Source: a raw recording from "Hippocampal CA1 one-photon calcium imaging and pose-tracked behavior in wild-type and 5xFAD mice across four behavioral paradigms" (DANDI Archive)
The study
A collection of 201 miniscope sessions from 47 mice in three open-field tasks and a contextual fear task, meant for asking how CA1 cells represent place, movement, objects and context across days, genotypes and treatments.

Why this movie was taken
It is one recording of many, not chosen for what it shows. Wild-type female H06, 8 months, moves freely in a round 98 cm arena with black, white and striped floor sectors, a week after a session on a striped floor. Dorsal CA1 is imaged through a GRIN lens; GCaMP6s (AAV, CAG promoter) brightens as calcium rises in active neurons. Left: fluorescence, fixed contrast. Right: local dF/F above each pixel's 30th percentile, diffuse background removed, 0 to +14.1%; field-wide changes show only on the left. Ten raw frames are averaged per frame (about 0.34 s each, 178 frames, 59.43 s, from 44 s into the session). Pixels 2.53 µm. Rigid motion correction; no bleaching correction; lossy compression leaves blocky texture. The behaviour video is not shown. Scored behaviour: by the wall throughout, speed 0-1 cm/s; rearing 2.8-3.7, 5.4-10.9, 13.3-14.1, 14.8-16.2, 16.9-19.6, 20.3-23.9, 24.4-27.3, 33.9-34.5, 44.2-45.8 s.

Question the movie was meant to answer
Where and when does CA1 fluorescence change during this minute, and does any change relate to the scored behaviour?

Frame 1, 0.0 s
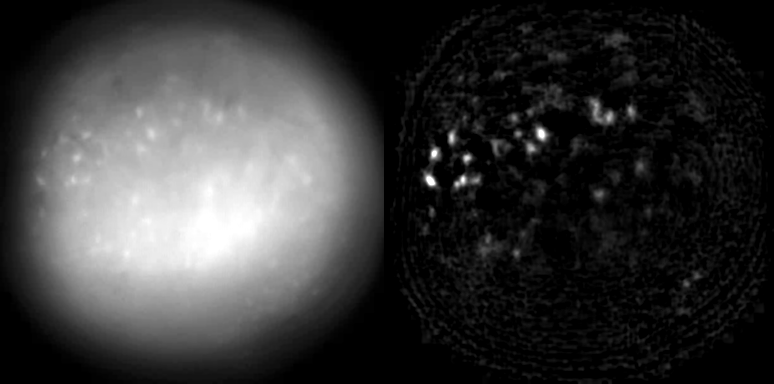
Dorsal CA1 of this freely moving mouse is a thin sheet of pyramidal cells driven by CA3 and entorhinal inputs and restrained by local interneurons. In other work, many pyramidal cells fire at particular places, and when a mouse pauses, population bursts can occur during sharp-wave ripples. Spikes let calcium into the soma, where GCaMP6s binds it and brightens, then dims over a second or more, so each signal is a slow trace of recent firing. The CAG promoter does not restrict expression to pyramidal cells. Because H06 stays by the wall, nearly still, with repeated rears, the minute tests CA1 activity during pausing and rearing more than place coding across the arena.

At this moment, before the first scored rear, only a subset of cells is active. Roughly fifteen to twenty-five compact, soma-sized sources, depending on how faint a source is counted, stand above their own baselines, clustered near one edge of the field and along a band toward its centre. They are probably pyramidal somata, and adjoining sources may be overlapping cells. Their calcium was already raised when the clip began, so its onset is unseen. The broad raw glow mostly reflects out-of-focus cells and neuropil, shaped by the lens's uneven illumination, so its pattern does not map which cells are active.

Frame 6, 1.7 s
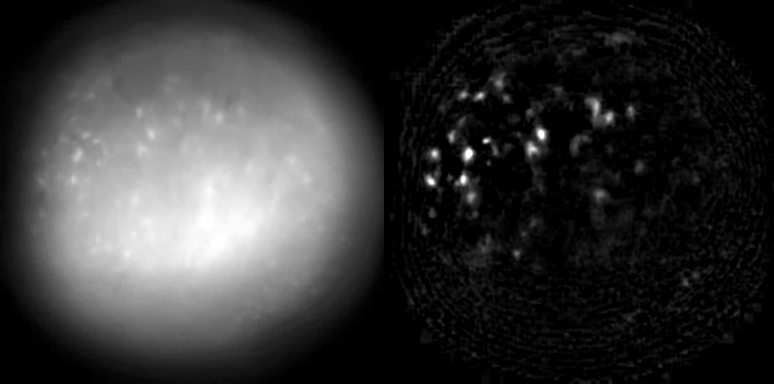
A second, partly overlapping set of CA1 cells joins those already active, while the mouse is still and before its first scored rear. Between about 0.3 and 0.7 s, several sources rise nearly together above and among the cluster near the field's edge, and they stay raised. One cell in that cluster then brightens sharply at about 1.3 s while its neighbours barely change, which is best explained by its own burst of spikes. The brightest central cell stays high and two edge cells dim slowly, as expected of GCaMP6s after, or during, sparse firing.

The earlier, shared step could be a brief population burst, such as a sharp-wave ripple during pausing, but no field potential was recorded to show it. Some of these sources are curved rather than soma-shaped, and a dark patch in the raw tissue nearby sharpens at the same time, so a slight tissue or focus shift may contribute.

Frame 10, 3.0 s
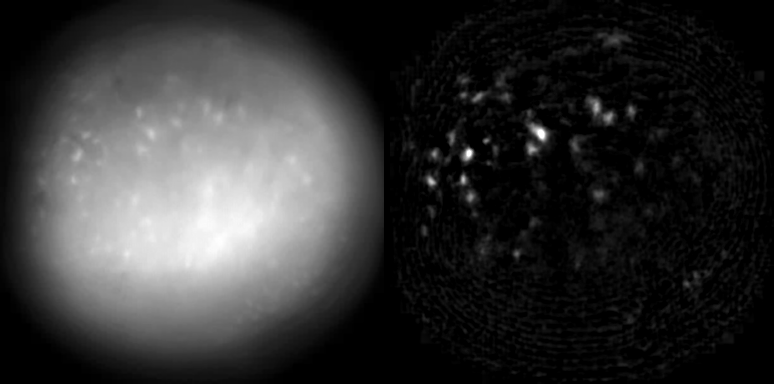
Most of the CA1 cells that were active before are now quieting, and the whole field is dimming with them, while one spot near the field's centre becomes active again. The edge cluster and the sources above it dim gradually from 1.7 to 3.0 s, as expected if their spiking has slowed or stopped and calcium is being cleared while GCaMP6s slowly releases it. The diffuse raw glow has fallen about 7% since the clip began, everywhere but most toward the active edge. A shared fall in neuropil and out-of-focus cell activity would do this, though bleaching, blood absorption or a focus change could contribute. The sources that rose together earlier fell slowly rather than stepping back, which favours a real calcium transient over a brief focus shift.

Against this decline, the brightest central source intensifies and extends on one side between 2.0 and 2.4 s, then stays high. A neighbouring cell has probably fired beside it, though a fresh burst in the same cell, including its proximal dendrite, would look similar.

This rise precedes the first scored rear at 2.8 s, and no new group of cells brightens as the rear begins. One cell's timing cannot show a link to rearing, and GCaMP6s may not yet report spikes fired at its onset.

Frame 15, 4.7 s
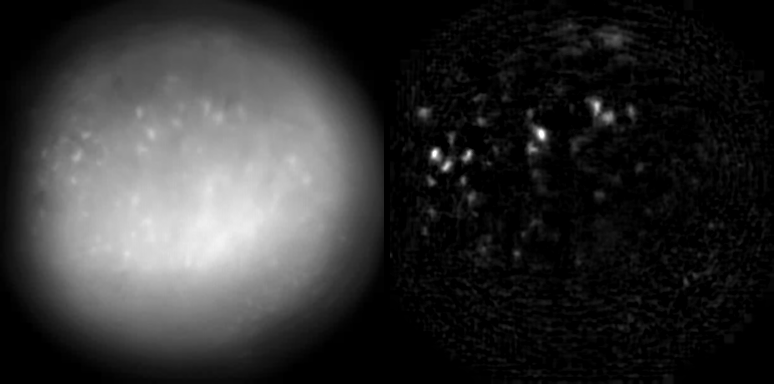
Three CA1 cells near the field's edge become active one after another around the end of the first rear, while most earlier active cells keep quieting and the whole field dims a few percent more. One cell that was already active when the clip began, and had since faded, fires again: it brightens sharply between 3.4 and 3.7 s and stays high. A more isolated, dimmer cell farther out rises by about 4.0 s, and a third, between the first cell and its bright neighbour, builds from 4.0 to 4.7 s. Separate bouts of spiking best explain this: a single population burst or focus shift should move them together, yet adjacent cells fade meanwhile.

The bright neighbour and the curved sources above the cluster decline gradually, consistent with calcium clearance and slow GCaMP6s decay. The brightest central cell stays high, probably from continued firing or slow indicator decay.

The first cell's rise falls near the rear's scored end at 3.7 s, and the others follow while the mouse is down again. They could reflect posture change or simply ongoing sparse firing; one rear cannot distinguish these.

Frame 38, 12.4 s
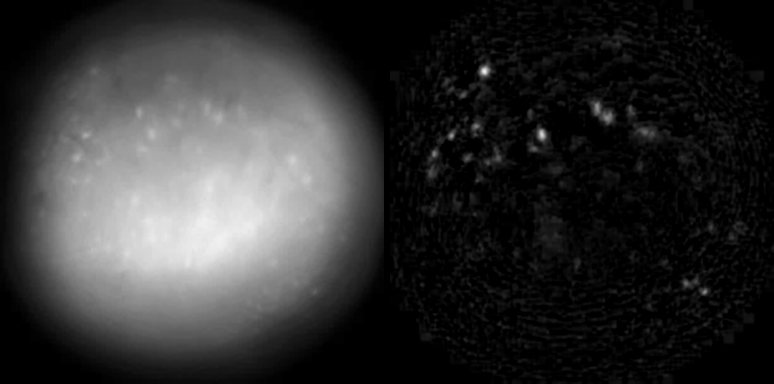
CA1 activity first steps up in several places together, just after the long rear (5.4-10.9 s) begins, then passes among small groups of cells. Between about 5.4 and 6.4 s at least six sources rise within a second: an edge cell that had been fading doubles its signal, the outermost edge cell recovers, a group above the cluster appears, and a source beside the central cell climbs. Shared input could recruit them, although the posture change might also shift focus; the wide separation and unchanged neighbours favour real calcium entry in at least the brighter cells.

The three strongest edge cells then quiet at different times: the cell between the other two is already falling at 6.0 s, the re-fired inner one fades by 8.7 s, and the outermost stays high until about 9.7 s. A patch above the central cell jumps at 7.4 s, a pair stands out near the opposite edge by 8.7 s, and another compact cell is bright by 11.1 s and remains so after the mouse comes down. These staggered onsets probably reflect different cells' own spiking. A broad patch below the outermost cell, strongest during the rear, could be out-of-focus cells, neuropil or tissue movement.

The central cell and the pair beyond it decline smoothly, with no visible new step in the brightest. Repeated firing is possible, but slow drift, bleaching or slow indicator decay could look the same.

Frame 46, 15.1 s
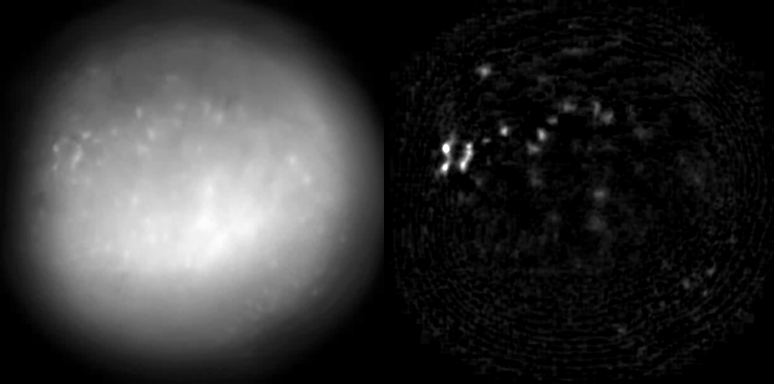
A tight group of cells at the field's edge fires or is otherwise driven to high calcium, the strongest coordinated rise in this group so far. One compact cell leads, rising faintly by 13.8 s and clearly by 14.1 s, as the short rear ends; this cell has also fired earlier in the clip. By 14.8 s its signal has become a beaded, curved band, and two spots flank it across a dark gap; all stay high at 15.1 s. Neighbouring somata probably burst nearly together, perhaps through shared input, but one cell filling its processes, or cells beside a vessel, could also look beaded.

Smaller sources along the band toward the centre also come up by 14.8 s, while the isolated bright cell and the pair near the opposite edge dim. This mixed change, as the next rear starts at 14.8 s, could include tissue or focus shift; the leading cell's earlier rise favours real calcium entry there. The main rise falls between two rears or at the second's onset, so its link to rearing is unproven.

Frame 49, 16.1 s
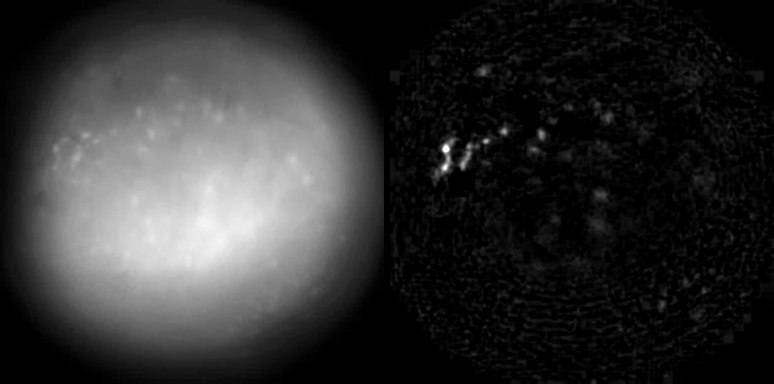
The edge group is now splitting: the beaded band that led the burst fades steadily from 15.1 to 16.1 s, while the two outer cells stay high. The band's cells have probably slowed or stopped firing, so calcium clearance and slow GCaMP6s decay dominate there, whereas the outer cells either keep spiking or fired more strongly. These different time courses favour at least two separately active units over one cell filling its processes. The two outer spots also become joined by a faint bridge, which could be a process, an out-of-focus neighbour or a small tissue shift.

One small cell just inward of the group brightens between 15.1 and 15.4 s and stays raised, probably from its own spiking. Several sources farther along the band toward the centre dim meanwhile, and the isolated cell weakens further.

All this falls within the 14.8-16.2 s rear, yet cells move in opposite directions, so CA1 shows no uniform response to the posture.

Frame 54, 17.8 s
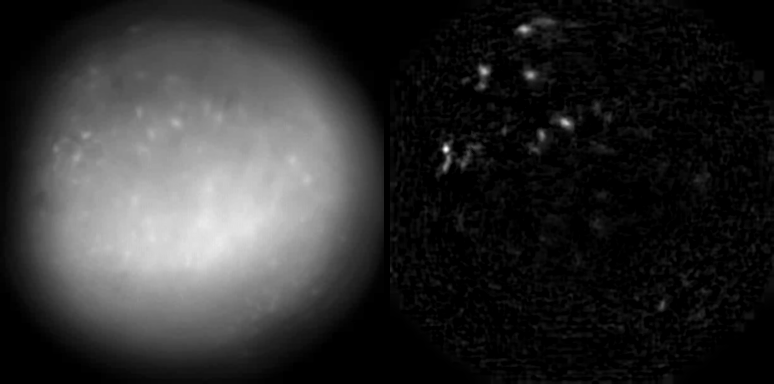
CA1 activity moves from the fading edge group to at least four sources spread across the neighbouring tissue, which rise in sequence. The isolated cell that was bright before the edge burst, only weakly raised at 16.1 s, fires again, climbing through 16.5 to 16.8 s, and a smaller spot joins it by 17.1 s, perhaps a second cell or a process. A cell along the band toward the centre rises next, clearly by 17.1 s and more strongly by 17.5 s. Two more, one beside the isolated cell and one at the field's margin, stand out by 17.5 s. Separate spike bursts probably drive these steps, although the streak beside the marginal source could reflect tissue movement.

The edge band and the small cell inward of it keep dimming as calcium clears; one outer cell stays brightest. The diffuse raw glow falls about 8% from 15.1 to 17.8 s across the field, so neuropil or deeper-cell activity probably drops while these few cells rise; focus change or blood absorption could also lower it.

The isolated cell rises before the 16.9 s rear; the others cluster around its start, suggestive but not proof of a link.

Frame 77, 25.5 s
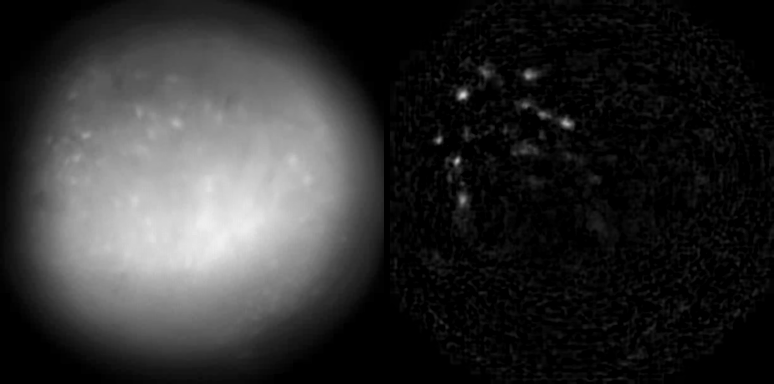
One CA1 cell on the band toward the centre fires a strong burst during the rear that began at 20.3 s. Its calcium, raised but steady or slightly falling, doubles between 20.8 and 21.2 s, then declines through 25.5 s, a fast rise and multi-second fall typical of GCaMP6s. A small cell between it and the edge group rises at 21.2-21.5 s and decays over about three seconds. An edge cell fires at 22.2 s, after the group's brightest cell has dropped by 20.5 s.

The outlying cell, its neighbour and the marginal source dim by 19.5 s, recover together at 20.1-20.5 s and nearly vanish by 24.2 s. A compact cell beside them is silent at 19.5 s, rises with them to a peak at 20.8 s, fades, and fires again at 24.5-24.8 s. The neighbour returns in the same step and the outlying cell weakly by 25.2 s, but the marginal source does not. Repeated shared input is possible. Lateral movement is too small to create these rises, yet focus shifts as the mouse rears could still move separate cells together. Because both recoveries fall within about half a second of a rear's start (20.3 and 24.4 s), this hints at a posture link, perhaps mechanical, not proof of rearing-related firing.

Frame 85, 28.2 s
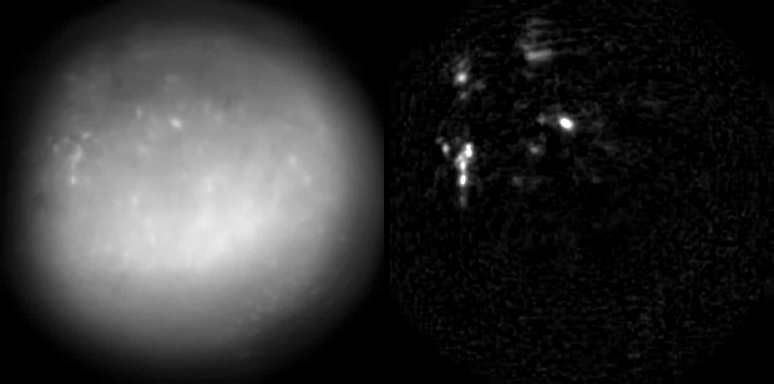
A second strong burst builds in CA1 as the mouse comes down from the 24.4-27.3 s rear. Most active cells first dim together by 26.5 s. One compact edge cell then fires, jumping by 26.9 s and staying high, while its dimmer neighbour remains separately visible, so these are two cells, not one displaced. After the rear ends, by 27.9 s, the band cell that burst at 21.5 s brightens again and the edge sources beside the compact cell begin to rise. By 28.2 s they form a bright beaded column.

One edge cell leading its neighbours as a rear ends resembles 13.8-14.8 s, so shared input probably recruits this group repeatedly. The near-simultaneous rise in the distant band cell would fit a brief population burst. However, the streaked source at the field's margin points to tissue movement, and landing could also shift focus. Two similar sequences make a post-rear link worth testing, but do not establish it.

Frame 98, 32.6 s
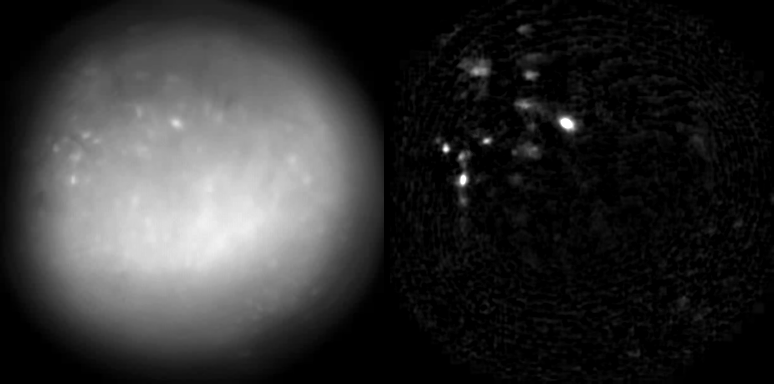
The edge group's shared burst breaks up into separate cells, while the band cell stays strongly active for more than four seconds. The outer neighbour reaches full brightness by 28.5 s, then the beaded column fades through 30.2 s as its cells probably stop firing and calcium clears. The compact lower cell dims with them but jumps again by 30.9-31.2 s, best explained by its own new burst, and it and the outer neighbour then stand out. The band cell sits at the display ceiling, but its raw signal holds at about 20% above its surroundings to 30.2 s and steps to about 27% by 31.2 s, so it fires again at nearly the same time as the lower cell.

A further shared rise follows at about 31.9-32.6 s: a small cell inward of the edge group fires sharply, and weaker sources on the band, at the field's margin and among the outlying cells come up with it while the whole-field glow rises about 3%. The first outlying source splits into a row of spots and fades by 31.2 s; the diffuse patch present by 32.6 s lies near the isolated cell seen earlier, too far away to be the same source displaced. It is probably other cells, blurred by focus.

No rear is scored here, so strong or shared CA1 activity does not need rearing.

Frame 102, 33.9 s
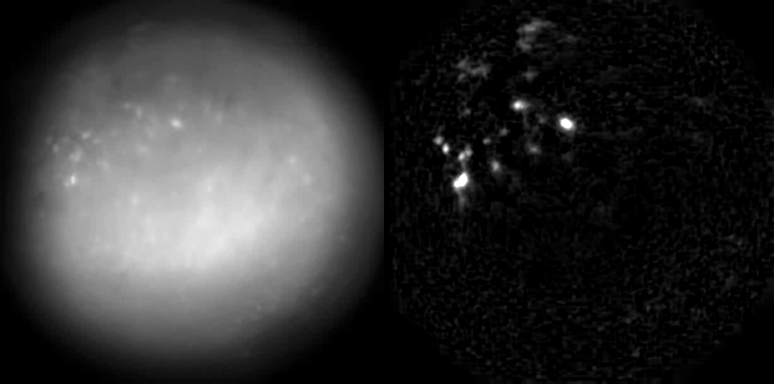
Several CA1 cells start firing one after another just before and at the start of the brief 33.9-34.5 s rear. The outermost edge cell rises first, by 32.9-33.2 s, and then holds. Next, a spot beside the compact lower cell appears faintly at 33.2 s, is distinct by 33.6 s and merges with it by 33.9 s. This is probably an adjoining cell bursting, although a process of the same cell could look similar. At 33.9 s a cell inward of the edge group appears, and a source on the band, diffuse until 33.2 s, becomes compact and bright. The staggered onsets point to separate spiking, with the first ones preceding the rear.

Meanwhile, the diffuse outlying patch fades and the streaked marginal source returns, so focus or tissue shift may contribute, particularly to the band source's sharpening. The strongest band cell keeps its size and remains at the display ceiling, arguing against a large field-wide shift. The small inward cell dims, so the response is again mixed.

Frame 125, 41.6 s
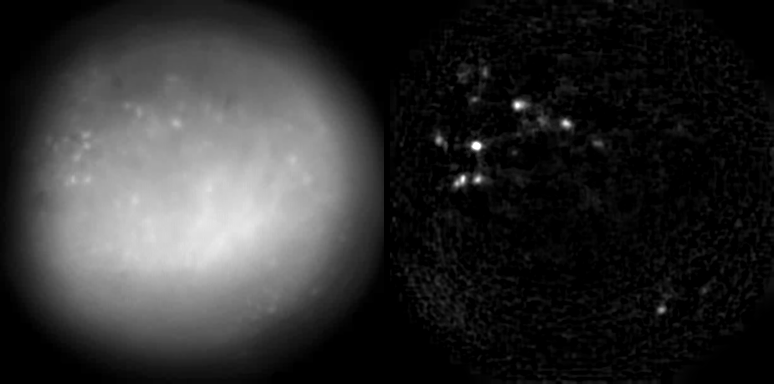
After a last few onsets at the brief rear, CA1 quiets until about 37.6 s, then fires in two steps while the mouse stays down. Most edge and band sources fade from 34.6 to 37.6 s as firing probably slows and calcium clears. The strong band cell's decline is hidden by the display ceiling until about 38.6 s, but its raw signal falls smoothly throughout, halving in about eight seconds.

In the first step, the upper edge cell jumps between 37.6 and 37.9 s and then decays to less than half by 40.6 s, a separate brief burst. The spot beside the compact lower cell fades by 37.6 s but is bright again at 38.9 s, supporting two adjoining cells rather than one cell and its process.

In the second, at 41.0-41.6 s, the upper edge cell fires much more strongly and at least four other sources rise with it within about 0.7 s: a cell inward of the lower pair, the other band source, the outermost edge cell, and a cell across the field that was dark before. Onsets this close and this widely spread fit brief shared input, perhaps a population burst during pausing, though no field potential was recorded. The lower pair and strong band cell keep dimming, arguing against a uniform focus shift. No rear is scored here, further weakening a strict rearing link.

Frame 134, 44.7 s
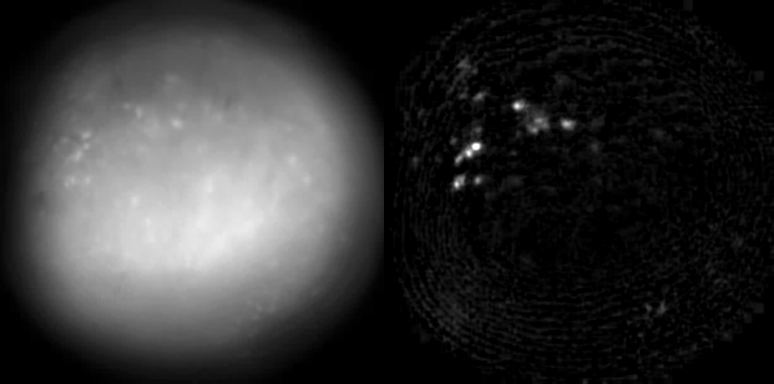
A chain of CA1 sources beside the bright upper edge cell becomes active just before and into the rear that begins at 44.2 s. A separate spot is faint at 42.6 s, clear by 43.0 s and elongates by 43.6 s; a second bead then brightens between it and the bright cell by 44.3 s, linking all three. Because the farther spot leads, neighbouring cells firing in turn is likelier than calcium spreading from the bright soma into its process. A compact edge cell has led a beaded group before, though not always the same cell. Here the group's rise starts while the mouse is still down, so shared input is a better guess than rearing or landing.

The outermost edge cell fades by 43.6 s, and the lower pair's inner partner dims. A diffuse patch between the band cells strengthens from 43.6 s, perhaps out-of-focus cells or neuropil. From about 42.7 s the glow of the whole field also climbs, by some 5-6% at 44.7 s. This begins over a second before the rear, so rearing did not start it. Around the rear's start, ring-like texture spreads and the source across the field splits, so movement or focus may contribute to these later changes.

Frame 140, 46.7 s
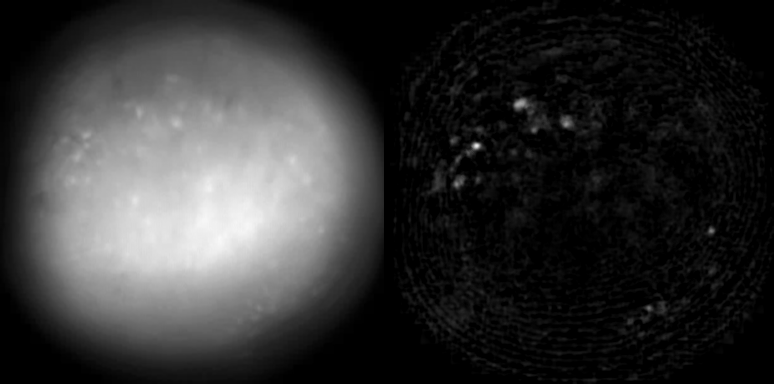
CA1 activity wanes in the beaded edge chain during the rest of the rear, while a different cell at the opposite side of the field becomes active and, once the mouse is down, the whole field begins to brighten further. The chain's two outer beads fade steadily from 45.0 s, and its bright soma also loses about a third of its raw signal by 46.7 s, less obviously because it started at the display ceiling. The shared decline fits cells that have stopped firing while calcium clears. The lower pair and the diffuse patch between the band cells dim too.

The new cell is faint at 45.3 s, distinct by 45.7 s and strongest around 46.0-46.3 s. It also shows as a point in the raw tissue, which favours its own spiking, though the split source not far from it spreads into a row of spots in the same period, so tissue shift may contribute.

After the rear ends at 45.8 s, both band cells look broader and the raw glow rises by a few percent everywhere, not only in the centre. Neuropil and deeper-cell activity could do this, as could a landing-related focus or blood-flow change. The glow was already rising before the rear, so landing alone does not explain it.

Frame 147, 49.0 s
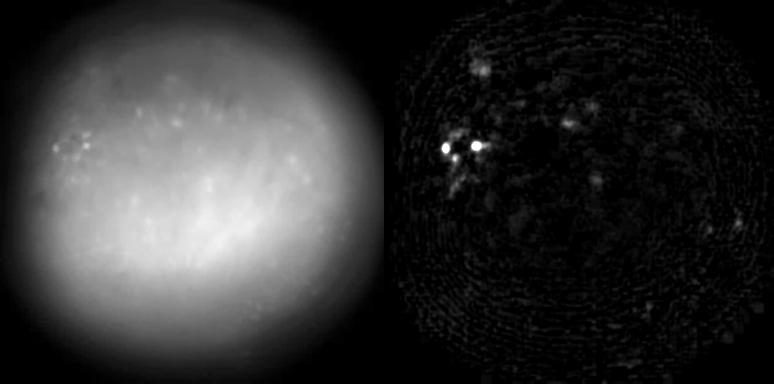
The whole CA1 field reaches a peak of fluorescence as the edge group fires again, with the mouse down and hardly moving. The raw glow peaks at 47.0-47.3 s, about 13% above its level at 42.7 s and across every part of the field, then falls by roughly 6% by 49.0 s. It is probably summed neuropil and out-of-focus cell activity, perhaps a rise in arousal: in head-fixed mice, CA1 place cells change their firing with arousal during immobility (PMC13400744). In other sessions of this dataset the glow rises when mice run, but none does so here. Blood absorption or focus could contribute.

As it peaks, a small edge source rises at 46.7-47.0 s, and the compact soma that had been active in the chain brightens from 47.3 s and reaches the display ceiling by 47.7 s without moving, best explained by a fresh spike burst. A bright outer cell jumps at 48.0-48.3 s, with a smaller cell between them and a bead on the soma's inward side. Recurring shared input is likely, though the soma does not clearly lead. More than a second separates these rises from the last scored rear.

Thin arcs and the lower pair's curved streak suggest some focus shift. The band cell weakens further by 48.3 s, and a diffuse outlying source strengthens at 49.0 s.

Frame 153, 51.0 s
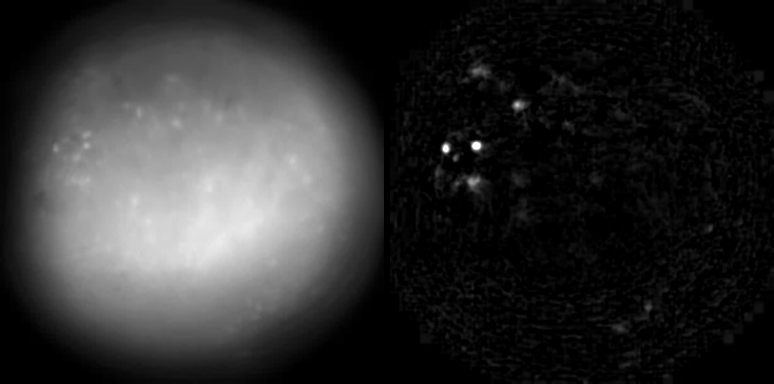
CA1 activity passes from the edge group's shared burst to two sources that had last fired together with the upper edge soma nearly ten seconds earlier, while the mouse stays down. The two brightest edge somata sit at the display ceiling, but their raw signals are already falling, by about a quarter since 49.0 s, so their bursts have slowed or ended and the ceiling hides the decay. The smaller cell between them, the surrounding arcs and the bead fade through 51.0 s, as expected when spiking stops and calcium clears.

Meanwhile, a spot at the inner end of the lower curved streak is distinct by 50.0 s and broadens by 50.7 s as the streak dims. It also becomes clearer in the raw tissue, which favours a cell firing, though its blurred outline allows for an out-of-focus neighbour or small shift. A band source is faint at 50.0-50.4 s, then jumps by 50.7 s and sharpens, best explained by its own spike burst. The return of both cells within a second supports recurring shared recruitment, but does not prove it.

The isolated outlying cell brightens to about 49.4 s, then weakens with the other band and central sources. The fixed positions of the two somata argue against large lateral movement, but not uneven focus drift. No rear is scored, so these onsets again occur without rearing.

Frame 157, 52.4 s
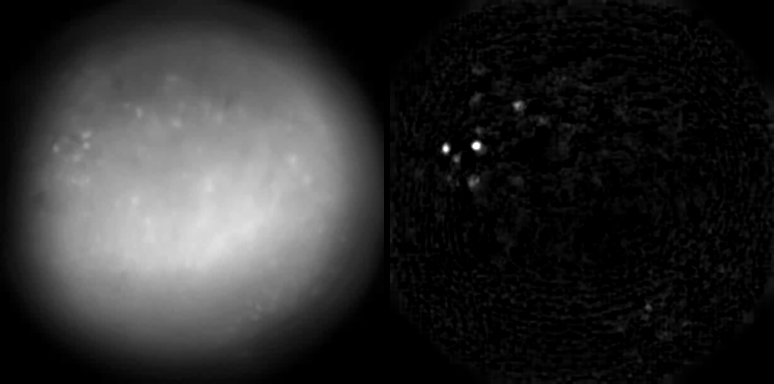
CA1 quiets over this interval, with no clear new onset, while the mouse remains down and the whole field dims. The two bright edge somata keep their positions and look nearly unchanged, but this is the display ceiling: in the raw tissue both decline smoothly, to about 60% of their peak by 52.4 s, without a visible new step. Slow calcium clearance and GCaMP6s decay after one strong burst therefore suffice, although tapering spikes could prolong the fall.

The two cells that came up around 50.7 s dim gradually. The spot at the inner end of the lower streak shrinks as its haze fades, and the band source weakens more slowly, as expected if each fired a limited burst and calcium is now being cleared. The diffuse outlying source almost disappears, and one of the pair across the field fades by 51.7 s. The raw glow falls another 4% or so, everywhere rather than in the centre alone, completing its return from the earlier peak; reduced neuropil or deeper-cell activity probably contributes, as may focus or blood absorption. The small cell between the bright somata fades, then shows faintly at 52.4 s, too briefly to call renewed firing.

